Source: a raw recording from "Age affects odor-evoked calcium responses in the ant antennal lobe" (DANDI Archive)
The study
The authors image calcium in the antennal lobe of living clonal raider ants (Ooceraea biroi, clonal line B) given general odorants, alarm pheromones or paraffin oil solvent, and ask whether odour coding differs between ants about two weeks old (nurse-like) and two months old (forager-like).

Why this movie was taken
It is one of many recordings across ages, odours and two concentrations (3% and 48%), not chosen for what it shows. A 60-day-old worker receives 48% isopropanol, a general odorant, triggered from 2.4 to 7.4 s. GCaMP6s in Orco-positive olfactory sensory neurons reports calcium in their axons in the glomeruli. Right antennal lobe; up is lateral, right is anterior, though the picture may be rotated or mirrored. Top row: mean of 4 planes 25-70 µm deep; bottom row: mean of 4 planes 85-130 µm deep. Left: fluorescence, contrast set separately for each row. Right: dF/F against the first 3 volumes (dark grey no change, brighter a rise, black a fall). 40 two-photon volumes, 1.21 s apart, 0-47.18 s; 0.385 µm per pixel. Only 8 of 33 planes are used, so glomeruli outside them are missed. Planes are aligned in x and y only; depth motion can cause flicker or mottling, and bleaching slow dimming.

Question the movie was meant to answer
Does calcium in the antennal lobe change around the isopropanol stimulus in this older ant, and if so where, when and in which direction?

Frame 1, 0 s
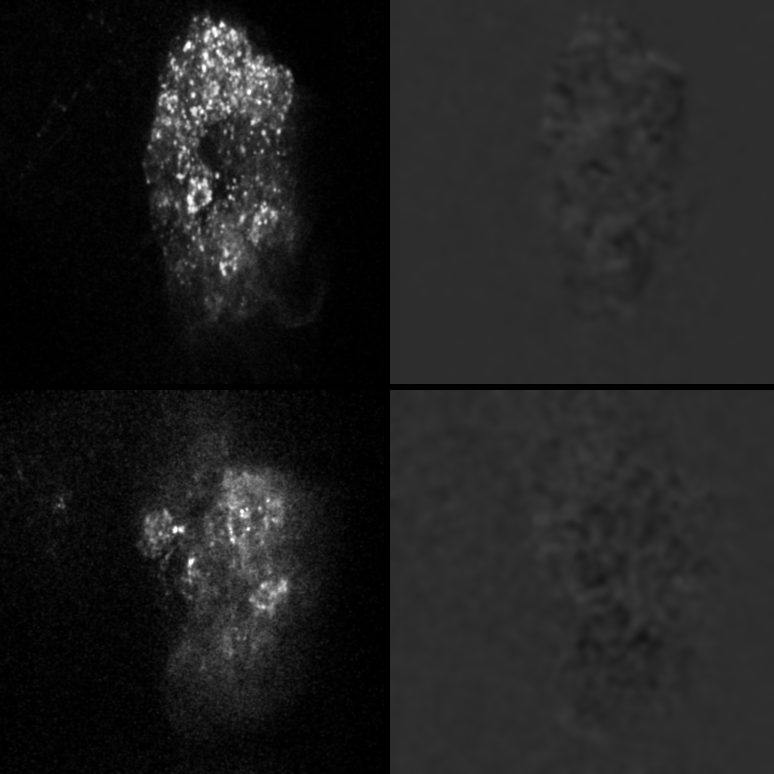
The antennal lobe is the ant's first olfactory relay, and here we see only its input: the axon terminals of Orco-positive sensory neurons, which carry GCaMP6s. In insects generally, neurons sharing an odorant receptor converge on the same glomerulus. Odorant opens receptor-Orco cation channels in the antenna, spikes travel down the antennal nerve, and calcium enters the terminals to drive transmitter release onto projection and local neurons. Clonal raider ants have about 500 glomeruli, so an odour should be encoded by which few of them light up. The test is whether concentrated isopropanol, arriving at 2.4 s, recruits any in this forager-aged worker.

For now the axons are at rest. GCaMP6s outlines a densely innervated superficial lobe, packed with bright puncta that are probably terminals or clumped indicator, around a dark pocket with few labelled axons. Deeper down, a few compact glomeruli stand out from a dimmer, more scattered background. This resting brightness mixes indicator level with resting calcium, so a bright glomerulus is not necessarily an active one. The dF/F maps show only fine mottling at both depths, with no glomerulus-shaped rise or fall; this volume is part of its own baseline, so near-zero change is expected.

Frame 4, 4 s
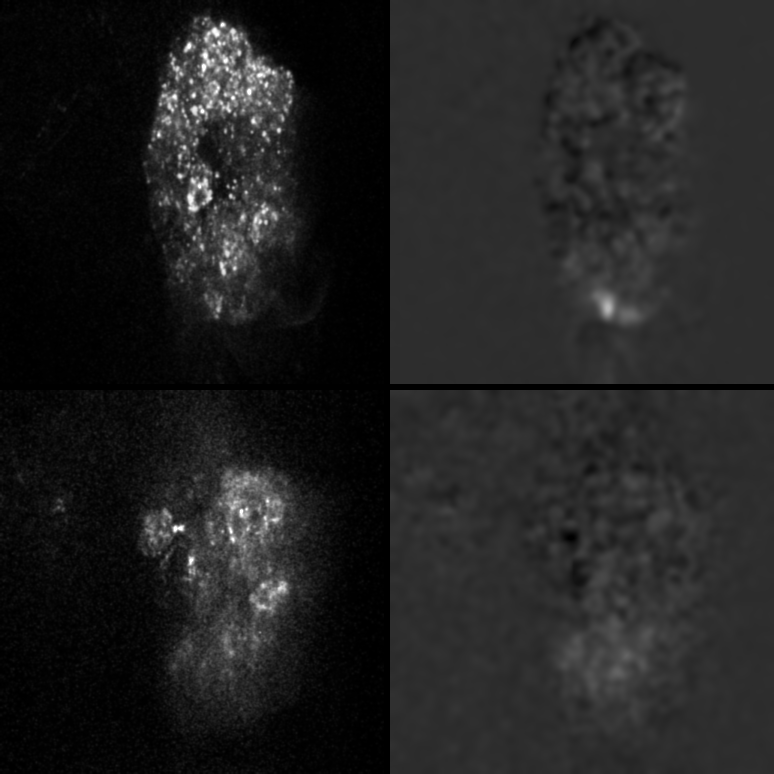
Sensory axons at one edge of the antennal lobe show the first change after the odour trigger, but whether isopropanol drives it is uncertain. In this volume the signal rises sharply, by about a third, in a compact patch with a weaker neighbour at the superficial lobe's medial tip (if the stated orientation holds), and terminals that were dim there now stand out in raw fluorescence. Nothing comparable appeared in the three volumes before. Such a small site fits one or a few glomeruli whose receptors bind isopropanol: spikes arrive, voltage-gated channels open and calcium fills the terminals. Yet in a second isopropanol recording from this ant the tip rises only about a third as much at this moment, so spontaneous firing or movement is also possible.

Deeper, the same end of the lobe brightens broadly and faintly. This may be out-of-focus light from the tip or weaker recruitment, but a fainter rise there before the odour makes it less secure.

Elsewhere the axons show no glomerulus-shaped response yet. Mottling has grown and dark spots flank bright deep puncta, suggesting slight tissue movement rather than inhibition. Movement could also contribute to the edge signal, so its persistence matters.

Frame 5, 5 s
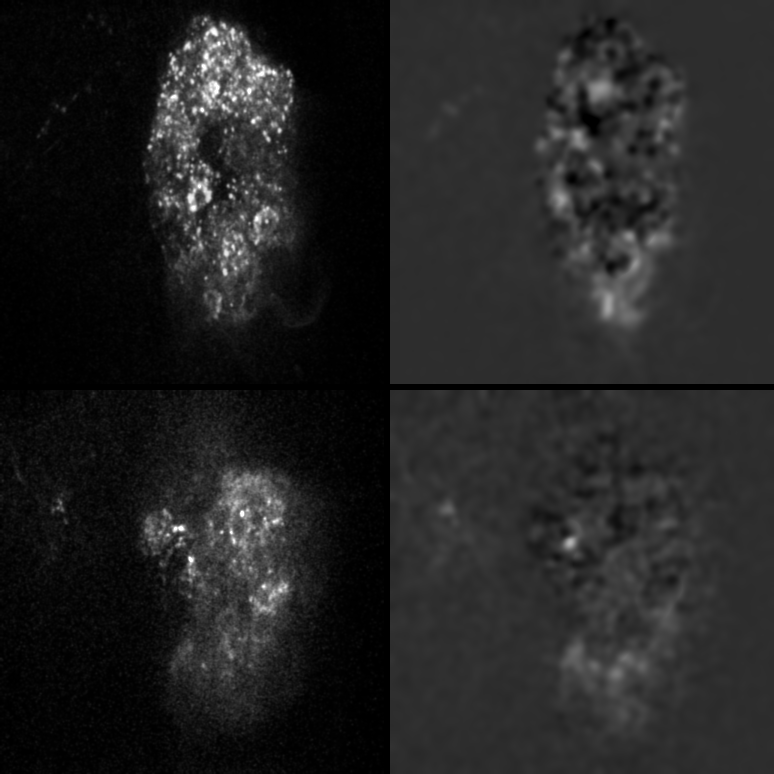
Sensory axons in several superficial glomeruli probably begin to respond to isopropanol now, in the same volume as the brain shifts in depth. A rounded glomerulus toward the lateral end and two patches along the posterior side, all at baseline at 4 s, rise by about 30 to 40%; in raw fluorescence the lateral one is a ring that brightens in place. An onset between one and two volumes after the trigger fits odour travelling to the antenna and GCaMP6s filling with calcium. A second isopropanol recording from this ant shows the lateral and the more medial patch rising in the same volume, and an alarm pheromone recording shows neither.

Movement is real too. Bright and dark patches sit side by side across the superficial lobe, other ring-shaped glomeruli sharpen into view, and faint labelled structures brighten outside the lobe at both depths. Beside the bright deep puncta, a dark spot has become a bright one, as expected if tissue moved rather than if axons switched from inhibition to excitation. The second isopropanol recording also shifts at this time, so displacement could contribute to the patches.

The medial tip stays above baseline with a weaker peak, and its rise spreads into the neighbouring lobe, as recruitment or displacement would both produce.

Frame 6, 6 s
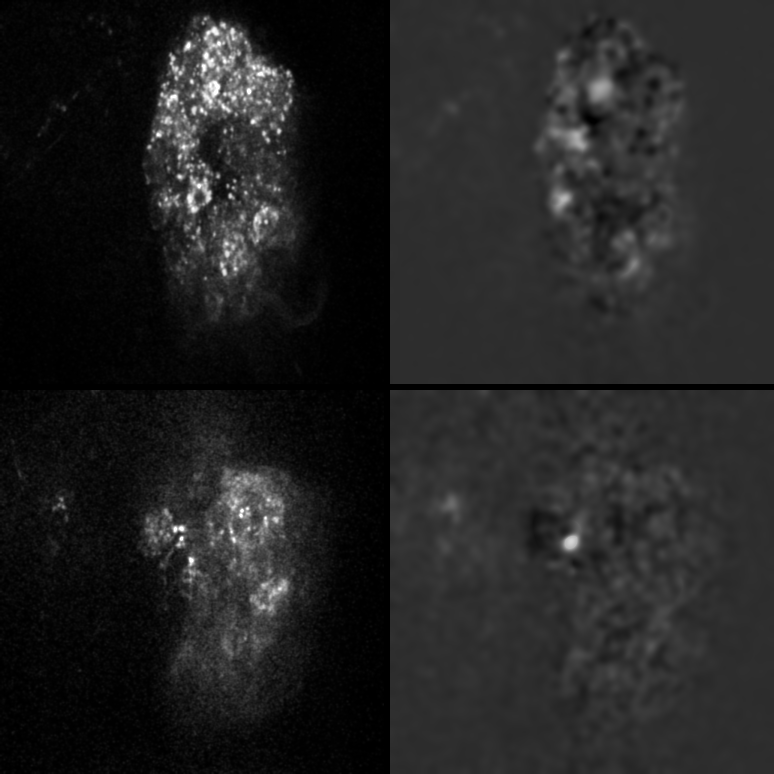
The axons of the rounded lateral glomerulus and the posterior patches reach their strongest calcium signal while isopropanol is nominally still on. All three have climbed to about 45 to 50% above baseline, although the mottling around them is starting to ease. A rise that grows over two volumes and outlasts its surroundings fits odour-evoked firing, with calcium building in the terminals of a few receptor classes. Dark areas still lie beside some of them, so displacement may add to it.

The terminals at the medial tip behave differently. They have fallen to baseline or slightly below, their raw fluorescence has dimmed, and the broad deeper rise at the same end has mostly gone. A short burst could do this: receptors can adapt, GABAergic inhibition sharpens responses in Drosophila sensory terminals (PMC4994068), and GCaMP6s signals after single spikes decay with a time constant near 0.7 s in mouse sensory neurons (PMC5898788). A loss this complete in one volume would still be quick, so movement may have shaped part of it.

The strongest deep signal is a punctum by the compact glomerulus, where bright spots have come into view, probably through displacement; labelled structures outside the lobe are also brighter. The tissue has not returned to its starting position.

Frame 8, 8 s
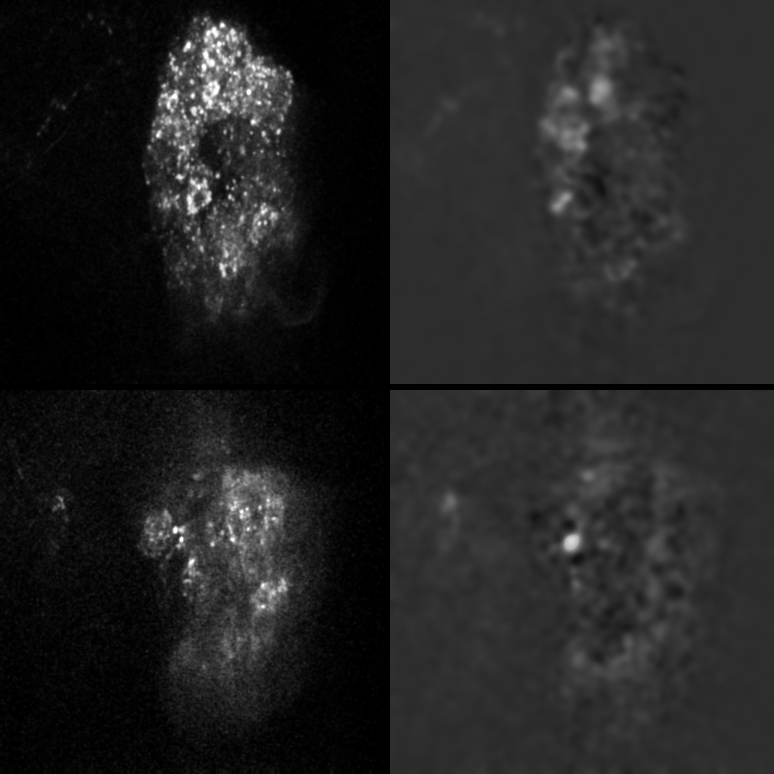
The sensory terminals of the rounded lateral glomerulus and along the lobe's posterior side (if the stated orientation holds) keep a raised signal just past the nominal odour offset, while most of the superficial mottling around them subsides. Three patches hold their places from 6 to 8 s. The lateral one stays near its peak at about 44%, while the two posterior ones have already begun to decline to about 35%, and the middle one has widened into a glomerulus-sized cluster. This steadiness while other glomeruli lose their displacement pattern supports isopropanol-evoked calcium entry, and lingering odour or continued firing could carry it past 7.4 s. In Drosophila, some sensory axons likewise stay active after an odour ends (PMC5960692). A lasting depth offset would also give stable patches, however, and the deep punctum and labelled structures outside the lobe remain raised too.

At the medial tip, two small spots rise again at 7 s and vanish by 8 s, so its axons flicker rather than follow the odour. Deeper axons show renewed mottling and a faint, patchy medial rise, but no clear glomerular response.

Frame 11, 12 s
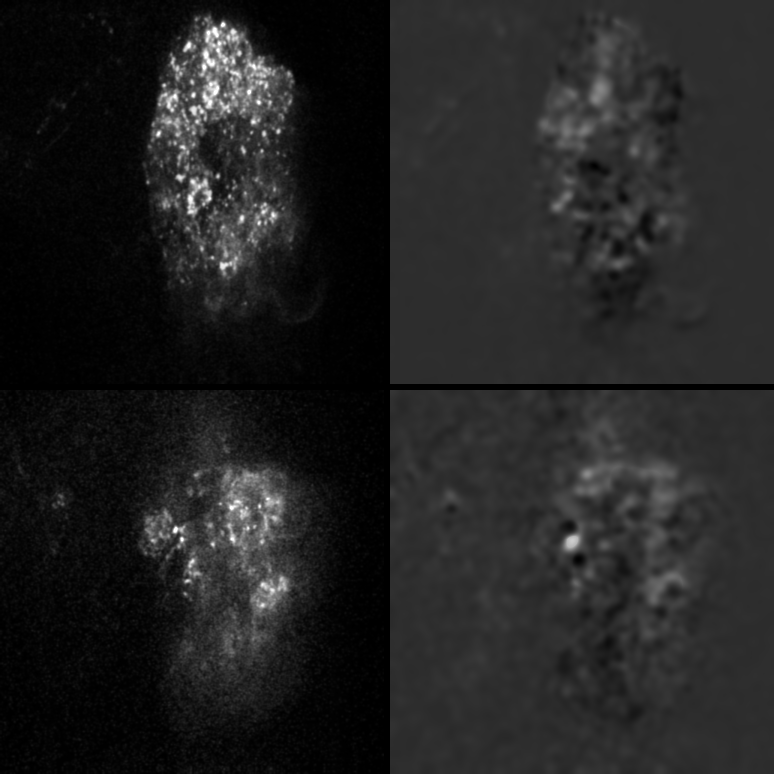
The calcium signal in the superficial sensory terminals fades over the 4 s after nominal odour offset, as expected when firing stops and calcium is cleared. The three patches stay in place and weaken: the rounded lateral glomerulus slowly, to about 33% above baseline, and the two posterior patches faster, to about 25 and 21%. A second isopropanol recording from this ant shows a similarly slow fall in the lateral glomerulus. The labelled structures outside the lobe fade over the same seconds, and faster. Their identity is unknown, so they may be labelled fibres or may show that changing depth adds to the fade.

The brain is still moving: from 11 s bright and dark spots fill the medial superficial lobe, and its tip falls below baseline. That fall is probably displacement rather than suppressed terminals. Deeper, the punctum beside the compact posterior glomerulus is also weaker than at 8 s, but it keeps dark flanks and does not rise at this place in the repeat recording, again pointing to displacement. The lateral rim brightens, and a ring appears around the compact anterior glomerulus at 11 to 12 s. Late calcium there is possible, but a dark-centred ring fits shifted tissue better. The medial deep signal merely flickers.

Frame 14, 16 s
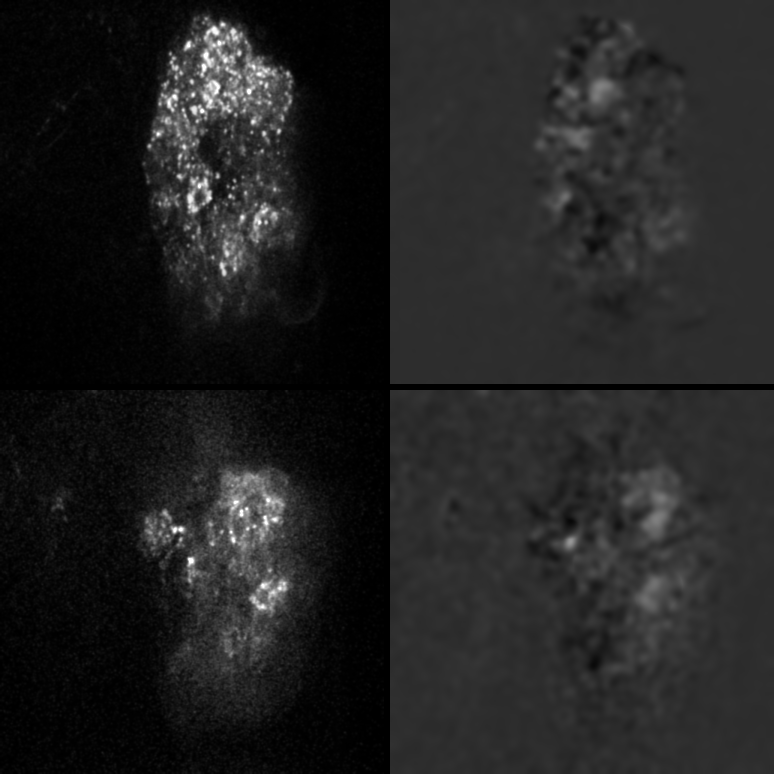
The brain settles for about 3 s and then jumps again, more than 8 s after nominal odour offset. From 12 to 15 s the axons keep nearly the same pattern of rises and falls at both depths. Within one volume at 16 s, ring-shaped glomeruli sharpen in the superficial medial lobe, the deep lateral rim drops from above baseline to below it, and the deep punctum loses about half its signal. Such simultaneous, opposite changes across many glomeruli fit movement in depth better than a late odour response. The medial tip's dark area also shrinks, supporting my reading of that fall as displacement.

Two deep anterior glomeruli now show fuller, smoother rises, and the ring seen at 12 s has filled in. They had been climbing slowly since about 10 s, so delayed calcium entry is possible, but the largest step comes exactly at the jump and movement probably supplies much of it.

The superficial terminals that rose with isopropanol pass through this jump almost unchanged, at about a third above baseline in the rounded lateral glomerulus and a fifth to a quarter in the posterior patches. The decline has slowed, but signals that ignore a jump which rearranges their neighbours are less likely to be made by depth alone.

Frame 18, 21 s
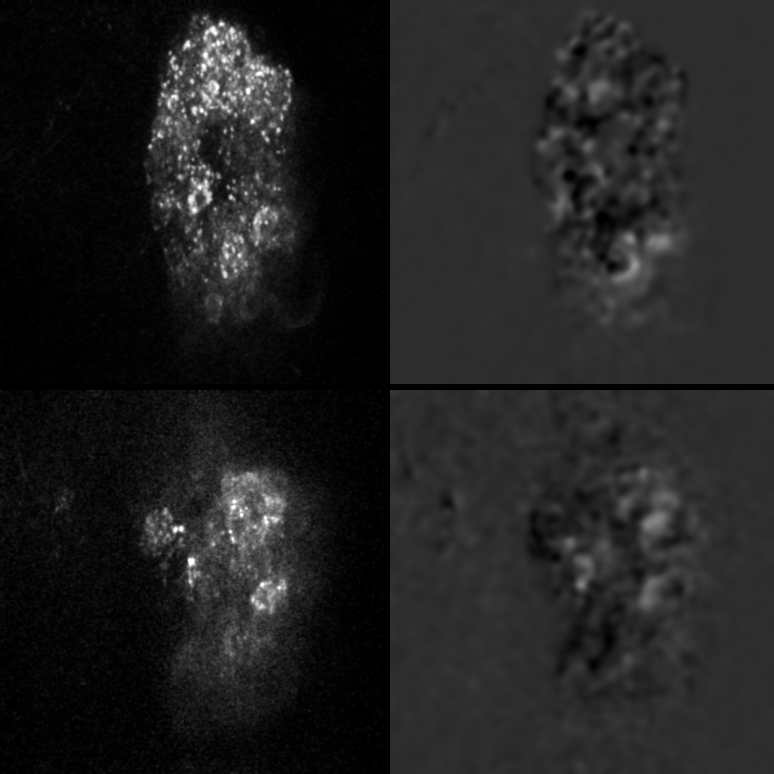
The brain is probably switching between two positions, so most fast apparent calcium changes more than 9 s after odour offset cannot be read as axon activity. Superficial axons show strong bright and dark mottling at 17 and 18 s, nearly lose it at 19 s, then regain almost the same pattern by 21 s. A medial glomerulus carries the same bright crescent beside a dark core each time. GCaMP6s axons are unlikely to clear and reload calcium this quickly in the same pattern across the lobe; returning tissue would do so easily. Gut or muscle contractions could drive it, but none is visible.

The rounded lateral glomerulus does not follow this switching. Its terminals decline from about 33% at 16 s to 21% at 21 s in both positions, continuing a slow fall from their peak during isopropanol, which is how lingering calcium would clear. Of the posterior patches, the middle one is nearly back at baseline, and the more medial one now partly rises and falls with the mottling. The deep anterior rises fluctuate and break into bright and dark parts, strengthening the movement reading there. The compact posterior glomerulus dips below baseline at 21 s while a neighbouring streak brightens, again suggesting displacement rather than inhibition.

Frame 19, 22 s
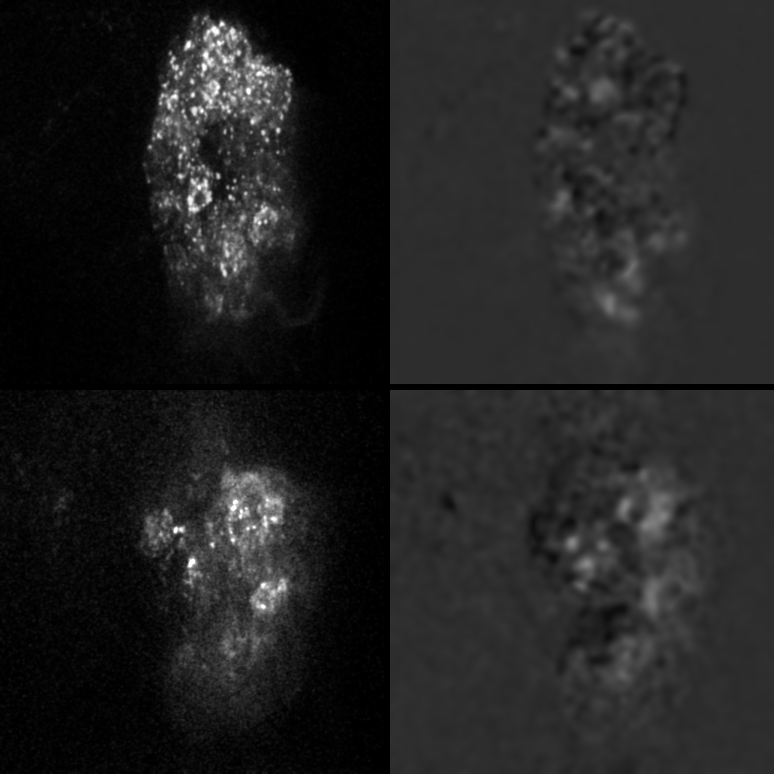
The medial tip of the lobe brightens again about 15 s after nominal odour offset, which weakens the case that isopropanol drove its sensory terminals at 4 s. A compact superficial patch rises at the tip by about half as much as then, and the deeper axons at the same end gain a faint rise, weaker than just after the trigger. The 4 s signal could therefore have been one position of a moving brain, a spontaneous burst, or a true response mixed with either.

Movement fits the rest of this step. The superficial mottling subsides, the medial glomerulus's bright crescent weakens, and the ring-shaped outline at the tip blurs in raw fluorescence, all within one volume. Deep spots beside the compact posterior glomerulus rearrange, with dark areas still alongside.

The rounded lateral glomerulus is now about 20% above baseline, less than half its peak during isopropanol, so its terminals do show a slow fall tied to the odour. The more medial posterior patch is weaker too, and the middle one is close to baseline. The deep anterior rises change shape rather than fade, so they show no such decay.

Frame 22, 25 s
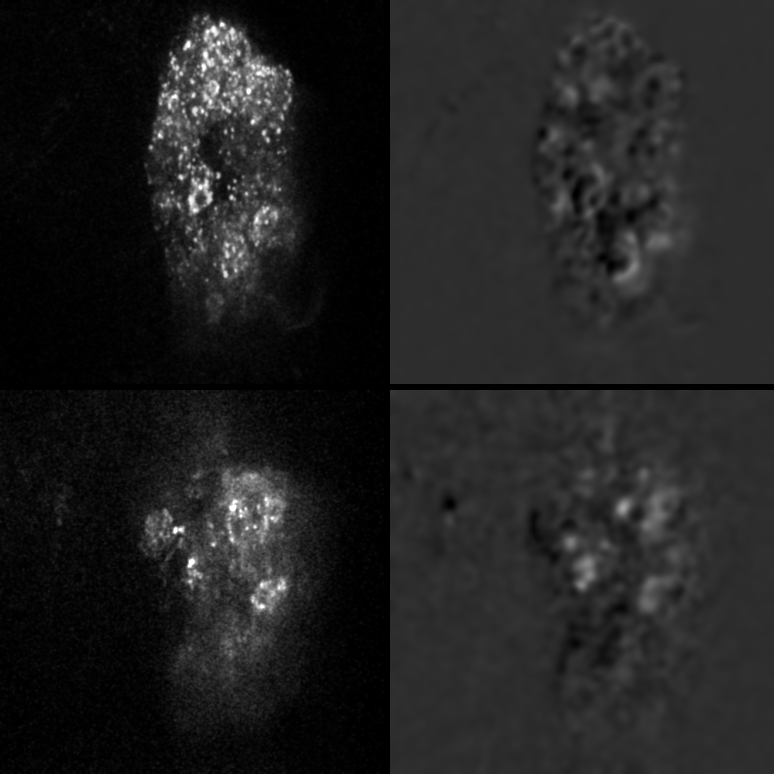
The medial tip's terminals lose their raised signal within one to two volumes, too briefly to suggest sustained firing; another passing brain position or a short burst could each explain it. The superficial patch has shrunk to a faint haze reaching past the tip by 23 s, then falls slightly below baseline at 24 s. The faint deeper rise at that end gives way to dark mottling by 23 s. A small spontaneous burst mixed with movement is plausible, because the tip begins to fade before the superficial mottling returns and a brief GCaMP6s signal can clear in about this time.

At 24 s the medial glomerulus regains its bright crescent and dark core, and both hold at 25 s as the tip's ring-shaped outline reappears in raw fluorescence. This third return strengthens the two-position reading. The deep anterior rises persist without steady decay, while a spot outside the lobe stays below baseline, suggesting lasting displacement or bleaching there.

The rounded lateral glomerulus keeps falling smoothly, to about 14% above baseline nearly 18 s after isopropanol, and does not follow the return of the mottling. None of the new changes is tied to the odour.

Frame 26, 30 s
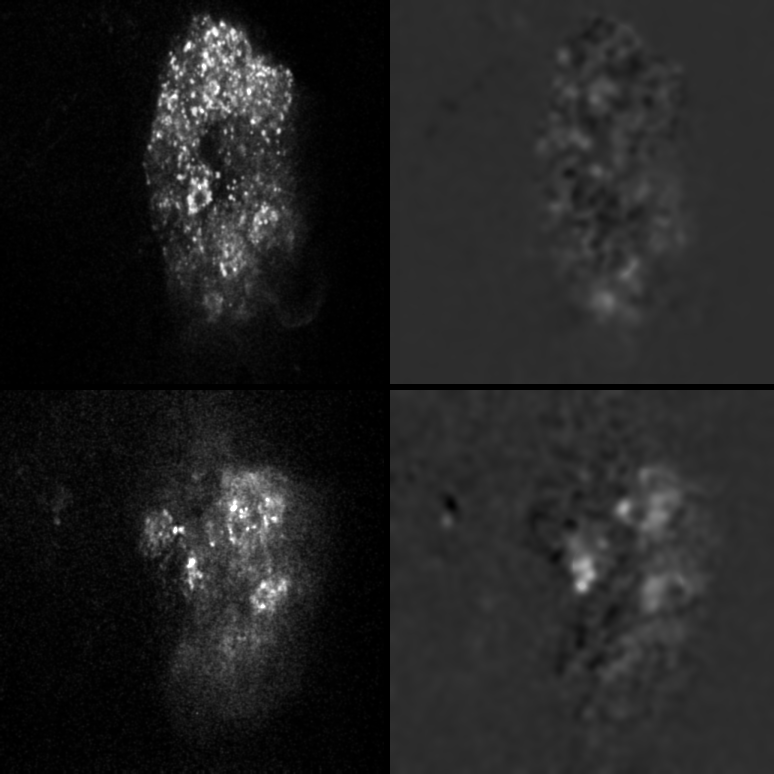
The medial tip's sensory terminals flicker again 20 to 23 s after nominal odour offset, probably from movement, spontaneous calcium entry or both. A compact rise appears at 27 s, disappears at 28 s, returns at 29 s and is weaker by 30 s. At 27 s the medial glomerulus keeps its crescent and the deeper axons at that end darken rather than brighten, so the tip can rise without the pairing I described at 22 s. Simple switching between two positions therefore explains it less fully, and a local burst of firing is more plausible. Losing nearly all the signal in one volume is quick for GCaMP6s, though possible after a short burst; the 28 s gap also coincides with stronger mottling across the superficial lobe, which could have moved the active terminals out of view.

By 30 s the mottling and crescent subside. The deep streak beside the compact posterior glomerulus has brightened steadily, from about 30% above baseline at 25 s to about 50%, which fits slow drift of bright terminals into the plane better than firing. The deep anterior rises also persist without steady decay, so none of these later changes points to isopropanol.

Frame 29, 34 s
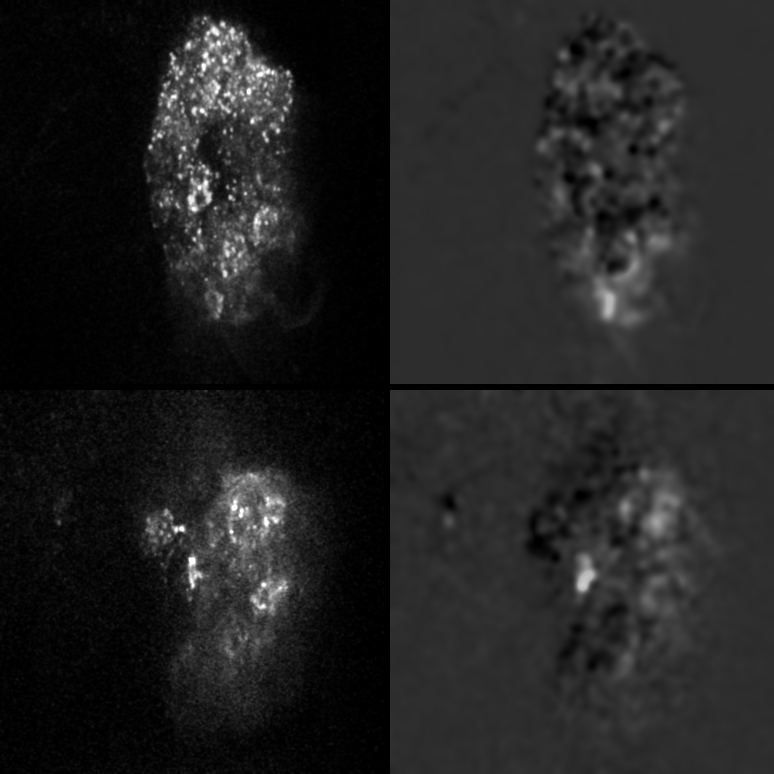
The brain makes another abrupt depth jump about 26 s after nominal odour offset, one of the largest so far, so the strongest apparent calcium changes here are probably displacement. The superficial axons are fairly quiet at 31 and 33 s. Within one volume they fill with dark and bright spots at 34 s, and the medial glomerulus regains its crescent and dark core. Deeper, the compact posterior glomerulus drops well below baseline although its terminals still look crisp in raw fluorescence, and the large anterior glomerulus shows a sharper ring outline. That fits a shifted optical section better than inhibition of these axons.

The medial tip's terminals fall to baseline or slightly below at 31 s, and a small spot returns at 33 s, before the jump. Spontaneous calcium entry could have started this rise. Its surge at 34 s, however, comes as a ring-shaped glomerulus sharpens at the tip, so movement probably supplies much of it. Repeated rises this long after isopropanol further weaken an odour reading at 4 s.

